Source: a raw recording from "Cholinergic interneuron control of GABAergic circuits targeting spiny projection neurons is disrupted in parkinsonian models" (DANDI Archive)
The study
The authors ask how striatal cholinergic interneurons, which release acetylcholine, act through GABAergic interneurons on spiny projection neurons, and compare healthy mice with Parkinson's disease models.

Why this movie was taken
It is one of many repeated trials imaging acetylcholine around electrical stimulation in control and model mice. This one is a control (male C57BL/6, mouse 1, slice 1, field 1, trial 2); nobody chose it for what it shows. Striatum in a live 280 µm sagittal slice was imaged by two-photon (920 nm) with GRAB-ACh3.0, a membrane sensor that brightens when it binds extracellular acetylcholine. Left: fluorescence, fixed contrast. Right: dF/F against the 3 s before the pulse, -20% (black) to +150% (white). One pulse is logged at 4.95 s, from a bipolar electrode outside the field. The clip runs 0-11.51 s, 225 frames, about 0.05 s apart. The scanned disc is 50 µm across, 0.13 µm per raw pixel, enlarged 3x; black corners and central dot are unscanned. Fine flicker is photon noise. Smoothing over 3 frames and in space (more on the right) blurs fast or small changes. Motion and bleaching are uncorrected. No structures are labelled.

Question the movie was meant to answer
Does the sensor signal change around a single electrical pulse in a control slice, and if so when, where and for how long?

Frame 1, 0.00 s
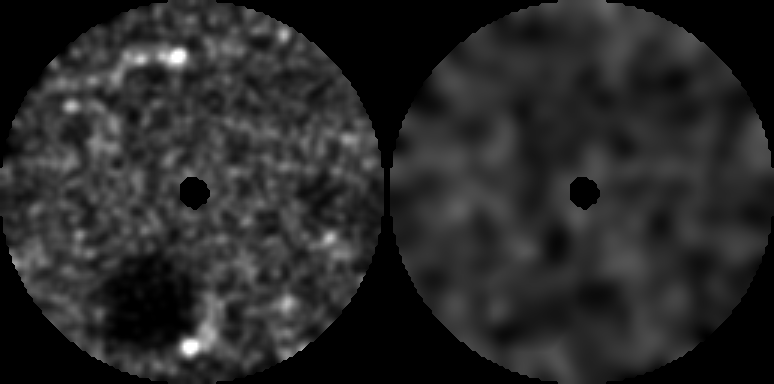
This small patch of striatal neuropil is at rest, almost five seconds before the pulse. Cholinergic interneurons make up only a few percent of striatal neurons, but their dense axons supply most of the local acetylcholine. They fire spontaneously in many slices, and acetylcholinesterase clears each release quickly. The acetylcholine acts on muscarinic receptors of spiny projection neurons and on nicotinic receptors of some GABAergic interneurons, which in turn inhibit the projection neurons (PMC9142149).

GRAB-ACh3.0, built on a muscarinic receptor, sits in cell membranes and reports acetylcholine reaching them from outside. Its fine-grained signal fills the neuropil of intermingled processes, while a round, sensor-poor gap about 12 µm wide is probably a cell body, of a size that fits a projection neuron. The brightest spots and the thin bright process near the edge may carry more sensor membrane, but intracellular sensor or autofluorescence would look the same; brightness marks neither responsive sensor nor release sites.

The dF/F is patchy and averages about 10% above the later baseline, with no focal or field-wide release standing out. Fluorophore not yet bleached by the scan could cause this as easily as raised acetylcholine. A steady acetylcholine tone could also be present, because it would be absorbed into the baseline. The pulse will test whether axons recruited together release enough acetylcholine to exceed this level, and how fast it clears.

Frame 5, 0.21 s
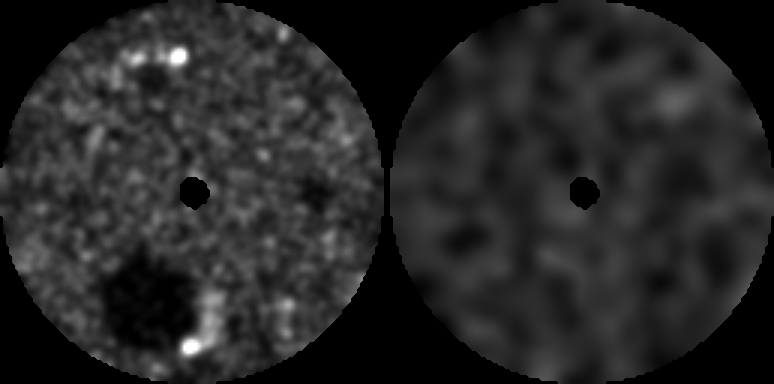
The neuropil stays at rest, with no acetylcholine release resolved above the noise in these 0.2 s. One small patch of neuropil, well away from the putative cell body, reads slightly higher over the last two frames. However, it is no stronger than other patches that came and went here, and the three-frame smoothing alone would carry photon noise across neighbouring frames.

Sensor kinetics also argue against reading these flickers as release: in other preparations GRAB-ACh3.0 takes hundreds of milliseconds or longer to dim after acetylcholine is removed, so a real release should fade gradually, whereas several patches here vanish within about 0.1 s. Single spontaneous spikes in a few cholinergic axons could still go undetected, since scattered, quickly hydrolysed release may add too little here. The sensor-poor cell body and the bright processes hold their positions, so tissue drift is not obviously distorting this baseline.

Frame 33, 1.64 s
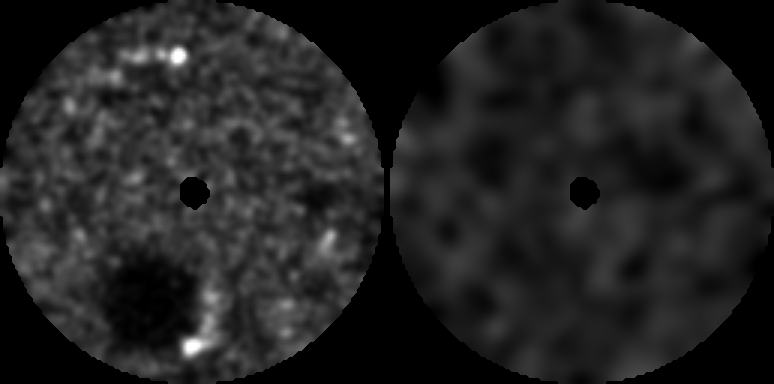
The neuropil remains at rest, and no acetylcholine release stands out over these 1.4 s. The slightly raised patch seen at 0.21 s is gone by 0.46 s, and later faint patches appear in different places without growing, spreading or fading in sequence, which supports the earlier reading of photon noise.

The longer quiet stretch is informative because striatal cholinergic interneurons in other slices fire irregularly at about 3-10 spikes per second (PMC8878708). If axons here belong to active cells, some spikes probably fell in this window, but unsynchronised release, rapidly hydrolysed, could merge into a low tone that this measure hides. Silent local axons would look the same.

The field as a whole has dimmed from about 10% dF/F at the start to about 2%, mostly in the first half second. Other control fields dim in the same way from the first frames, including one that barely responded to its pulse, so bleaching or another effect of starting the scan is likelier than a falling acetylcholine tone. The putative cell body and bright processes stay in place.

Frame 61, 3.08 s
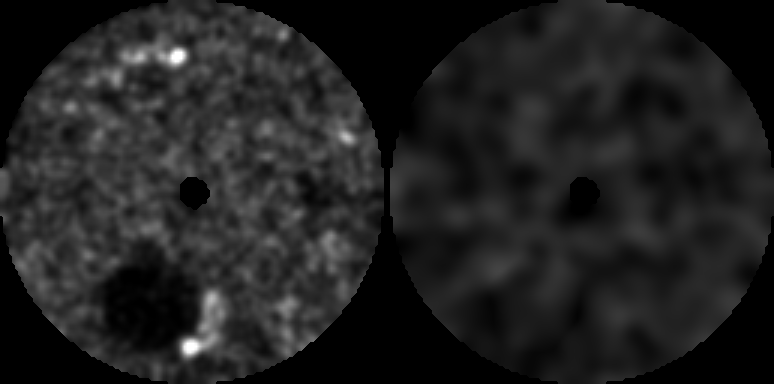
The neuropil is still at rest, and no acetylcholine release rises above the noise. Faint patches come and go at different sites, with none growing or spreading, and the neuropil beside the putative cell body behaves like the rest. The bright processes keep their positions and roughly their brightness, so the tissue that will report the pulse has not visibly moved.

From about 1.95 s these frames fall within the 3 s baseline itself, so an average near zero is partly built in and cannot rule out a steady acetylcholine tone. A large, synchronous release lasting hundreds of milliseconds should still stand out against that average, and none does. Cholinergic axons here are therefore probably silent, or firing too sparsely and out of step for their release to be resolved before acetylcholinesterase removes it. This gives the coming pulse a stable reference.

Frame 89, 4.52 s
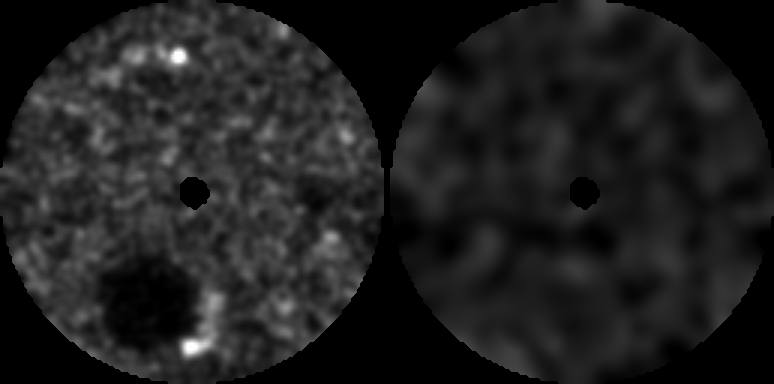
The neuropil stays at rest to within about 0.4 s of the pulse, with no acetylcholine release resolved. Faint patches still change place from one frame to the next, none spreading or fading gradually, and the putative cell body and bright processes hold their positions.

This quiet matters for the cholinergic terminals as well as for the sensor. In other striatal work, acetylcholine acts back on muscarinic M2/M4 autoreceptors to reduce further release, and terminals release less when stimulated again soon afterwards. With no large release visible for 4.5 s, the terminals here probably have not been depressed by a recent synchronous burst, although a steady tone hidden in the baseline could still restrain them. A lasting rise after 4.95 s would therefore be hard to explain as a continuation of activity already under way.

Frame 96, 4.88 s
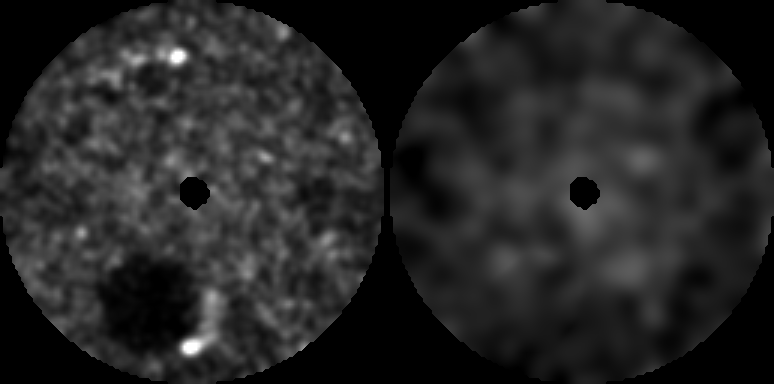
Acetylcholine is probably starting to rise across the central neuropil. The membrane sensor stays at its resting level through 4.83 s, then brightens in one frame over a broad area much wider than earlier flicker, to about 15-20% dF/F on average around the centre and 30% in places. The outer neuropil does not change, and the putative cell body and bright processes have not moved, so drift is an unlikely cause.

The label precedes the logged pulse by about 0.07 s, but this does not mean that the axons released early. The smoothing gives each neighbouring frame a quarter of the weight, so this frame borrows from the next, whose scan spans the pulse. A spiral scan ending at the centre would also sample the centre last, so the central bias more likely reflects scan order than where terminals lie. Three other control fields brighten first at the centre, in this same frame, which favours both explanations and makes a spontaneous release that merely coincided with the pulse unlikely. An electrical artefact remains possible; true release should spread or persist, whereas an artefact should vanish at once.

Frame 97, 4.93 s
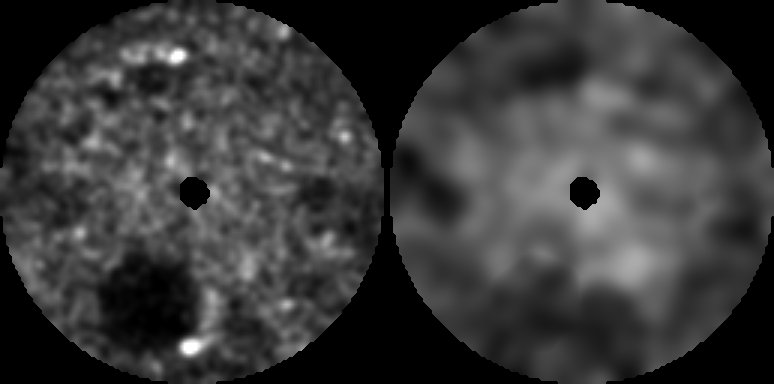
Acetylcholine is now very probably rising through much of the neuropil. The sensor's dF/F climbs to roughly 50-75% around the centre, and part of the outer neuropil has begun to follow, averaging near 20%. The neuropil sites that led at 4.88 s are still among the brightest, within a rise that is now broad and continuous, unlike the earlier flicker. The putative cell body and some peripheral patches lag, the former as expected where there is little sensor membrane.

The likely cause is the pulse firing many cholinergic axons together: calcium enters their varicosities, vesicles fuse, and acetylcholine reaches surrounding membranes faster than acetylcholinesterase removes it. The rise does not sweep in from one side, as a slow wave from the electrode might. Its central bias still fits scan order, so it does not map terminals.

The growth favours release, but smoothing could stretch a one-frame artefact over three frames, so persistence beyond that is the better test.

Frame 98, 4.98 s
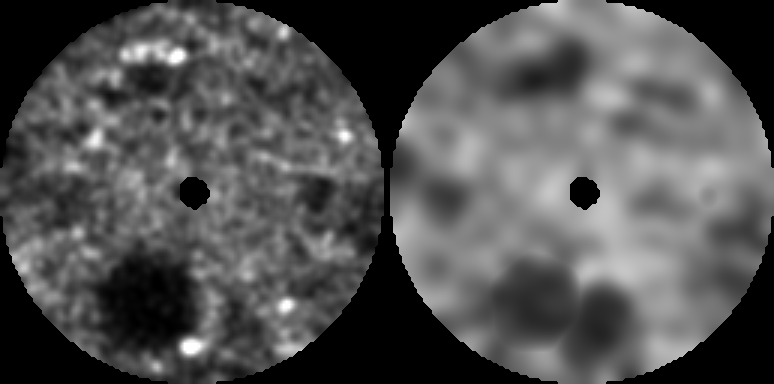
The rise in acetylcholine now covers nearly the whole field. The sensor's dF/F averages about 80% near the centre and 60% in the outer neuropil, which has jumped most since the last frame. This supports scan order, rather than a central cluster of terminals, as the source of the early bias. A one-frame artefact spread by smoothing would already be falling by its third frame, but the centre is still gaining, so synchronous release is now the better reading, though persistence is still to be seen.

Smoothing could turn an abrupt jump into this climb, so the true onset may be faster. Many cholinergic varicosities probably released together, close enough that their separate clouds of acetylcholine cannot be told apart at this resolution.

The putative cell body stays low, as expected without sensor membrane inside, and because dim areas are damped in this measure. The bright process beside it also barely responds, so its brightness is probably not responsive surface sensor; intracellular sensor or autofluorescence could explain it. A patch beside the upper bright process responds little despite average resting brightness, and may be a soma or large dendrite with little surface sensor. Neither need lack acetylcholine.

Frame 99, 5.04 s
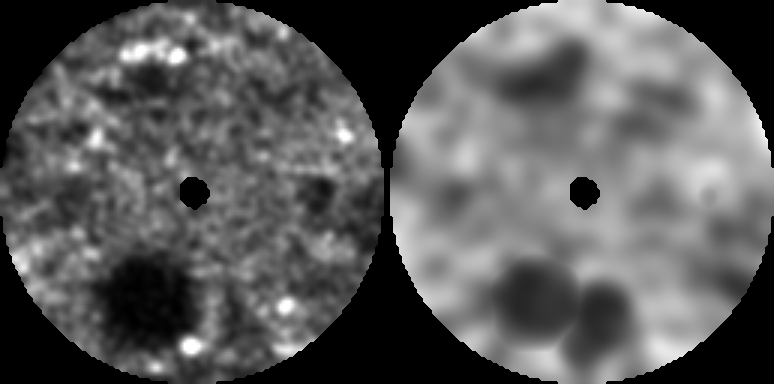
Acetylcholine stays high across the neuropil about 0.1 s after the logged pulse. The signal now outlasts what three-frame smoothing could stretch from a single-frame artefact, so synchronous release is strongly supported. The outer neuropil is still gaining, averaging about 80% dF/F and exceeding 100% in only a minority of places, while the centre has slipped slightly, to roughly 75%. The steep phase of the rise is therefore probably ending.

Because the scan may sample the rim and centre at different times, this shift outward need not be acetylcholine diffusing from centre to edge. The central dip is small, and it is too early to call it clearance. Acetylcholinesterase is probably already hydrolysing free transmitter, but sensor that has bound acetylcholine could stay bright after the transmitter begins to fall.

The putative cell body, the bright process beside it and the patch near the upper bright process remain weak in the same places, which favours stable differences in responsive membrane over noise.

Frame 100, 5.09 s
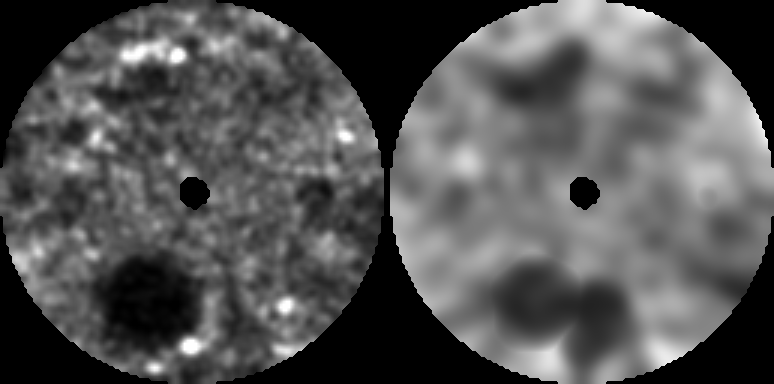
Acetylcholine release has probably passed its peak, and the sensor is beginning to dim. The central neuropil, which had slipped at 5.04 s, now reads lower again, averaging about 60% dF/F. Much of the outer neuropil has stopped gaining and slips slightly, to a little over 70%, though parts remain near 100%. A second step down over a broad area makes noise a less likely explanation for the earlier dip, but the change is still small.

A brief volley followed by hydrolysis would explain this: once the varicosities stop releasing, acetylcholinesterase removes free acetylcholine and bound sensor slowly lets go. Free transmitter may therefore be falling faster than the sensor shows. The decline is already gentler than the rise, as slow unbinding would produce, although continuing weak release could also slow it.

The weakly responding patches, including the putative cell body, keep their places, so tissue movement is unlikely to cause the dimming.

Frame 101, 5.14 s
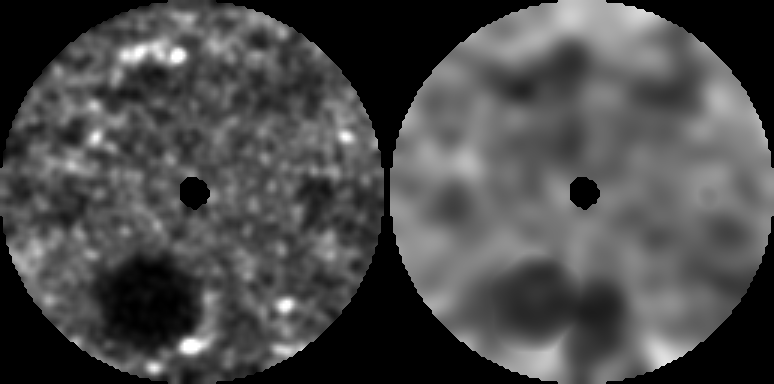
Acetylcholine is now being cleared across the whole neuropil. The centre falls for a third frame running, to about 50% dF/F, and the outer neuropil, which was only slipping at 5.09 s, now drops clearly to about 60%. The decline is broad and sustained, which noise does not explain, so release has very probably ended or fallen below hydrolysis by acetylcholinesterase. In other striatal slices, inhibiting this enzyme tripled the area of evoked transients reported by the same sensor (PMC13449880). Diffusion out of this patch probably adds little if the surrounding tissue released too.

The neuropil dims in most places together rather than shrinking toward one spot, as expected if the enzyme is spread throughout and the varicosities are dense. The rim's later fall matches its later rise, so scan order could still explain the lag.

The centre has lost nearly two-fifths of its peak in about 0.15 s, implying a time constant of roughly 0.3 s. Even a signal of this kind would not vanish within 0.1 s, so the comparison with brief resting flickers still favours noise.

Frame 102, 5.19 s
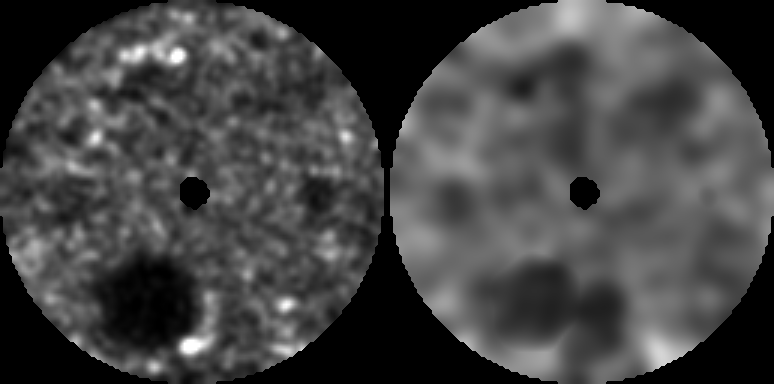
Acetylcholine clearance continues about 0.24 s after the logged pulse, with no second rise. The sensor's dF/F falls to about 40% in the central neuropil and 50% in the outer neuropil. Rim and centre lose similar amounts, about ten percentage points each, so the rim keeps its lead, as expected if the same decay is seen with a small lag.

This argues against a strong second volley, such as cholinergic interneurons being re-excited through the local circuit, although weak late release could hide in the decline. Free acetylcholine may already be near its resting level, because the remaining signal could largely be sensor that has not yet let go.

The low patch in the neuropil opposite the putative cell body looks broader and deeper. Lower responsiveness or noise could explain this as well as faster local hydrolysis. A small area at the rim beside the putative cell body still reads above 100%, having hardly fallen, but its persistence alone does not show continuing release.

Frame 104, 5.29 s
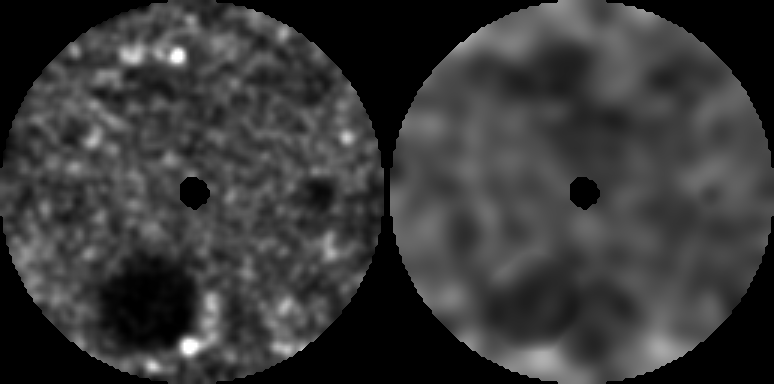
Acetylcholine's signal keeps fading about 0.34 s after the logged pulse, with no resurgence. The sensor falls over both frames to roughly 25-30% dF/F in much of the central neuropil and about 35% further out, around two-fifths of its field-wide peak. The loss per frame is now smaller than just after the peak, as expected if a shrinking pool of bound sensor lets go without fresh release. Acetylcholinesterase may already have removed most free transmitter, but sensor unbinding and hydrolysis cannot be separated here.

The weakly responding patches, including the putative cell body, stand out less as the surrounding neuropil dims toward them, which fits low responsiveness better than faster clearance. The low patch noted at 5.19 s opposite the cell body becomes less distinct, so its deepening was probably noise. The rim beside and beyond the cell body still reads about 80-90%, more than twice its surroundings, but it is dimming too. Higher local responsiveness explains much of this, and slower local decay remains possible; neither requires continuing release.

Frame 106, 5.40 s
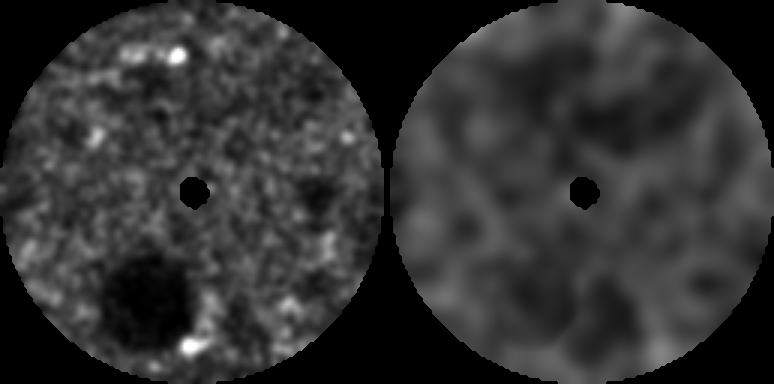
The acetylcholine signal goes on fading about 0.45 s after the logged pulse, more slowly now and with no second release resolved. The sensor falls to roughly 15-20% dF/F in much of the central neuropil and 20-30% further out, about three-tenths of its field-wide peak, so the field is approaching but has not reached rest. The rim beyond the putative cell body has dimmed to about 40-60%, still well above its surroundings. It started higher, but it also fades somewhat more slowly, so slower clearance or lingering release there cannot be excluded.

This flattening tail fits bound sensor letting go after a brief release, though a little residual acetylcholine or weak continuing release could also slow it. The receptors may therefore have seen a shorter pulse than the sensor shows: in other striatal work, nicotinic responses of GABAergic interneurons begin within milliseconds, while muscarinic signalling can outlast the transmitter.

With signal this low, photon noise again shapes much of the patchiness, so individual spots cannot be read as local differences in clearance without measuring them over many frames.

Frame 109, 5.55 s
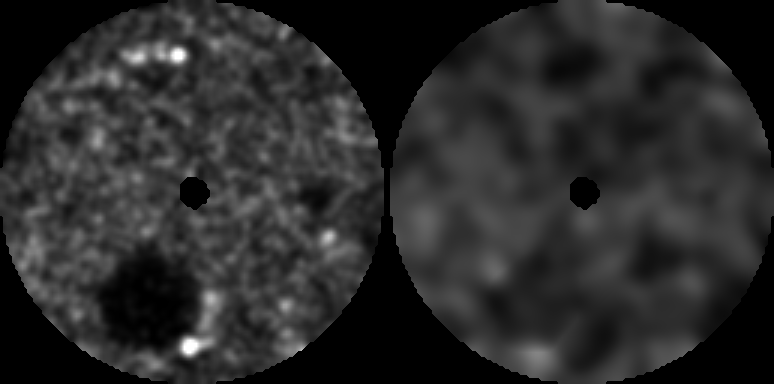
Acetylcholine's signal is now close to rest about 0.6 s after the logged pulse, having faded slowly over these three frames with no new release resolved. The sensor reads roughly 10-20% dF/F across most of the neuropil, and the centre and outer neuropil no longer differ consistently, as expected if both follow the same decay with only a small lag.

The putative cell body and the bright process beside it now barely stand out in dF/F, although the cell body is still plainly sensor-poor and in place. This strengthens the reading that they responded weakly rather than cleared acetylcholine faster. The bright tip of the upper process has slipped to about baseline or just below, which noise or slight bleaching could explain. A rim spot beside the cell body stays somewhat higher, but is too small to show continuing release.

The small remainder is probably sensor still unbinding, though a slightly raised acetylcholine tone would look the same.

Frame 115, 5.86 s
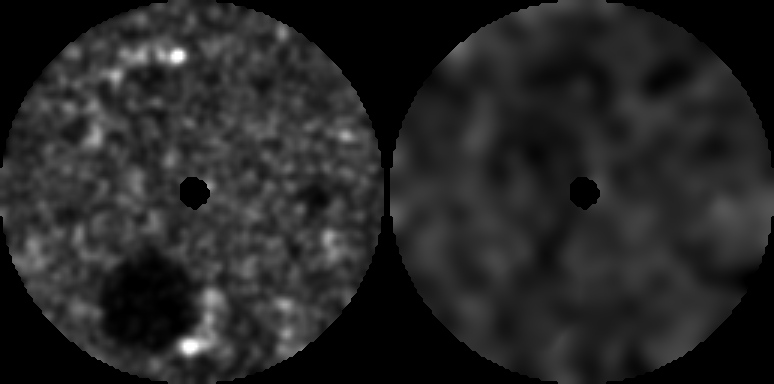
The acetylcholine signal has all but returned to rest about 0.9 s after the logged pulse, with no second release resolved. The sensor slips only slightly over these 0.3 s, to roughly 5-10% dF/F across much of the neuropil, and faint patches again change place much as they did before the pulse. The rim spot beside the putative cell body, still raised at 5.55 s, has faded into its surroundings, so it was probably noise or slow local decay rather than continuing release.

Most of the fall took about half a second, and only this shallow tail remains. That fits one brief, synchronous volley whose transmitter was hydrolysed while the last bound sensor let go. In other striatal work, cholinergic interneurons can pause after a synchronous excitation, which would lower acetylcholine tone. No lasting field-wide dip below baseline appears here, but unbinding sensor could mask a small one, and without an appreciable resting tone a pause would leave no mark.

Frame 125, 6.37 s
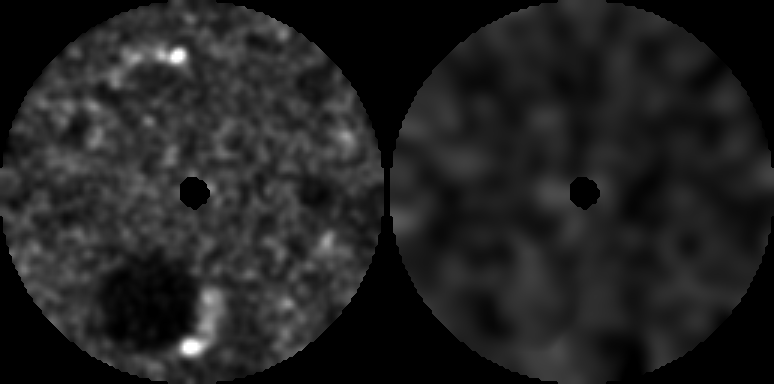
The acetylcholine signal is now back within the resting flicker about 1.4 s after the logged pulse, and no second release is resolved. The shallow tail left at 5.86 s slips by perhaps a few percent, to roughly 0-5% dF/F across most of the neuropil. Faint patches again come and go without spreading. The one beside the unscanned centre stays slightly raised over the last frames, but it is no stronger than resting flicker, so it does not show local release.

With most of the sensor probably unbound, a pause in cholinergic interneuron firing would be less masked than at 5.86 s. Still, no clear field-wide dip below baseline appears. Either resting tone was too low for a pause to show, or the cells paused too briefly or not at all. Slight bleaching could imitate a small dip, so this cannot decide between them.

The putative cell body and bright processes remain in place, so the return reflects the sensor's response ending rather than tissue moving out of focus.

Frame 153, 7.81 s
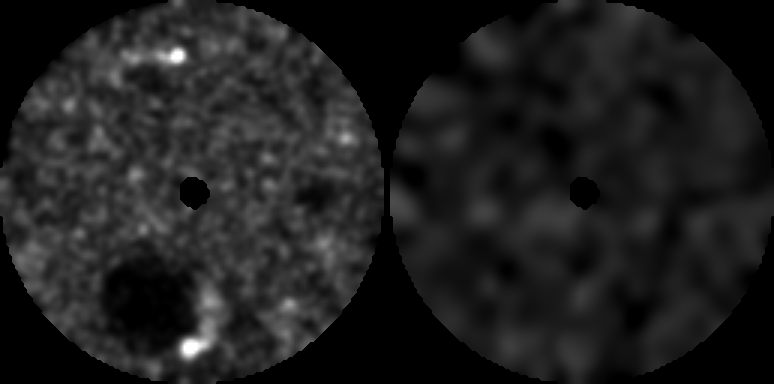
The neuropil stays at rest from about 1.4 to 2.9 s after the logged pulse, with no new acetylcholine release resolved. The sensor averages near zero dF/F, perhaps marginally below, and the patch beside the unscanned centre noted at 6.37 s is gone by 6.63 s, as expected of noise.

In other striatal work, cholinergic interneurons can resume firing after a pause with a rebound. No synchronous rebound large enough to lift the whole field appears here, although scattered spikes would go undetected, as they would have before the pulse. Any slight field-wide deficit is too small to separate a lower acetylcholine tone from bleaching.

The putative cell body and brightest processes hold position. The fainter end of the upper process and the nearby rim read low at 7.81 s, which noise or a small focus shift could explain, so this does not show local loss of acetylcholine.

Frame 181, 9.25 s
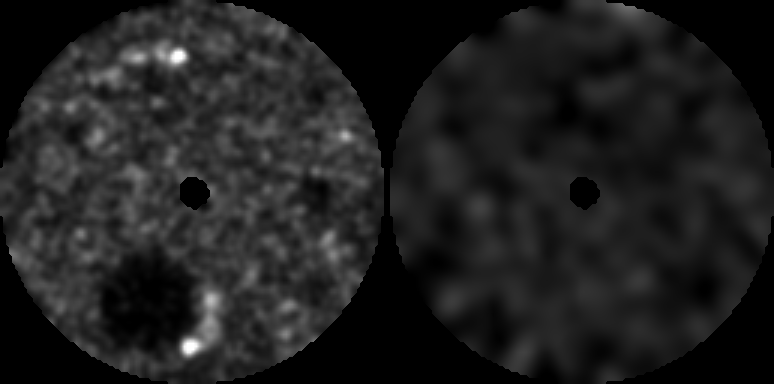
The neuropil stays at rest from about 2.9 to 4.3 s after the logged pulse, with no new acetylcholine release resolved. Faint patches keep changing place without growing or spreading. The fainter end of the upper bright process, which read low at 7.81 s, is visible again from 8.07 s, so that dip was probably noise or a passing focus shift, not a loss of membrane or acetylcholine.

The sensor averages about 2% below baseline. In other striatal work, pauses of tonically active neurons, presumed cholinergic interneurons, often last only 200-300 ms (PMC9142149, PMC5670143). A slight deficit persisting this long without recovering fits slow bleaching better than a pause, and a control field that barely responded to its pulse sinks by the same amount. A lasting fall in tone is not excluded.

One pulse thus left no resolved prolonged release. Whether the terminals could release as much again is unknown; only another pulse would reveal that.

